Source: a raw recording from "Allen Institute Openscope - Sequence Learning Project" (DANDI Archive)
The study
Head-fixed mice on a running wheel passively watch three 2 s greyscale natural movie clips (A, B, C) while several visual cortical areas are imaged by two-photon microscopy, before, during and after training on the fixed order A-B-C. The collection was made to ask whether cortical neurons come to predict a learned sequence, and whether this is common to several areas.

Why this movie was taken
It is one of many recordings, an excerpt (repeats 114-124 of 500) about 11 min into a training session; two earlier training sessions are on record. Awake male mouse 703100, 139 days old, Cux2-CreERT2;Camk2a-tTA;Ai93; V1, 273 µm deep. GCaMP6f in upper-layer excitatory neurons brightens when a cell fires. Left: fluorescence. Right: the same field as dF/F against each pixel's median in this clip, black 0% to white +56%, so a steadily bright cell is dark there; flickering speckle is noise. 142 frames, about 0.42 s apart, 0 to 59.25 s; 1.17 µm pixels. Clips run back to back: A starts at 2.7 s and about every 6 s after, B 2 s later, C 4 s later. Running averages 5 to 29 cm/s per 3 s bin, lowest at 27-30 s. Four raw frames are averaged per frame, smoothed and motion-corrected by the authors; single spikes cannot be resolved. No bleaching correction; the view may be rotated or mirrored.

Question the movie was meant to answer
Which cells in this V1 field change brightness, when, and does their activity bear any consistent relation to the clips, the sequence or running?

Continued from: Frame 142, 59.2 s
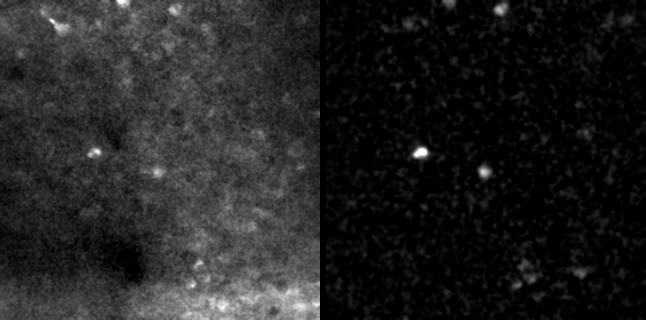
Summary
Upper-layer pyramidal cells in V1 combine visual, local, feedback and running-related input. Their spikes let in calcium, which GCaMP6f reports as brightening that outlasts the firing. Here firing stayed sparse throughout: usually a few somata were strongly active, and most faded within about a second as new ones rose. The network passed between scattered groups (13.4, 17.6 and 19.3 s) and near silence (16.8, 28.6 and 41.2 s). Many cells rose before a clip changed, including late-C bursts at 14.7 and 20.6 s, and some kept their signal into the next clip. Within this turnover a few cells kept their place in the sequence: an edge soma at B onset, a cluster cell beside the large dark patch early in C, and a soma between the dark patches about 1 s into C. Overall activity was somewhat higher in C than in A, in seven of nine complete cycles. At 59.2 s, early in B, the late-A cells were declining.

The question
The movie answers partly. Most cells were irregular, but about 8 of 75 active sites kept a position in the 6 s cycle more tightly than shuffled timing predicts, where about one is expected. The edge soma rose within about half a second of eight of ten B onsets (all but those near 10.7 and 16.7 s), never in C and twice mid-A. The between-patches cell fired about 1 s into seven of ten C clips (1.7, 8.0, 19.8, 25.6, 37.8, 43.7 and 50.0 s), also in B (clearly at 11.8, 23.5, 42.4 and 48.3 s), and did not start in A. A neighbour 40 µm away fired at the same point in the three C clips it missed (13.9, 31.9 and 55.9 s). The cluster cell fired early in five of ten C clips (7.1, 13.0, 31.1, 37.4 and 55.0 s). In a recording of the same field six days earlier, with clips in random order, the soma at the between-patches position also fired about 1 s into C, after grey, A or C, so B need not precede it and C content probably drives it. Its late-B firing could be a B response or anticipation. Activity per 3 s rose weakly with running speed (rank correlation about 0.5, 20 bins), less so without the slowest bin; in other work running raises V1 pyramidal visual responses (PMC5030095). Ten repeats of a fixed order cannot show prediction, though other work finds layer 2/3 V1 activity at the time of an expected but omitted stimulus (PMC10849505).

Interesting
First, the edge soma. In the random-order recording the soma at its position fired 0.4–0.9 s into six of eight A clips and at no B clip, yet here it fired mostly as B began. Training may have moved its firing toward the A–B change, or the soma may be a neighbour at a slightly different depth. Confidence is good for both timings and low for a learned shift; following the cell across all sessions, and omitting B after A, would test it.

Second, the bright pair's bodies were active separately (one alone at 19.3 s, the other at 45.8 s) and in succession near 50.4–50.8 s. At 45.8 s branches radiated from one body, so it is a soma and the joining process is probably its dendrite passing a second cell. I am fairly sure they are two cells; a fine z-stack would confirm it.

Third, neighbouring somata beside the large dark patch fired in turn from 30.3 to 32.8 s. This could reflect shared input or local connections, but confidence is low, because the order was seen fully once. Correlations across all 500 repeats against shuffled data, then single-cell photostimulation, would test it.

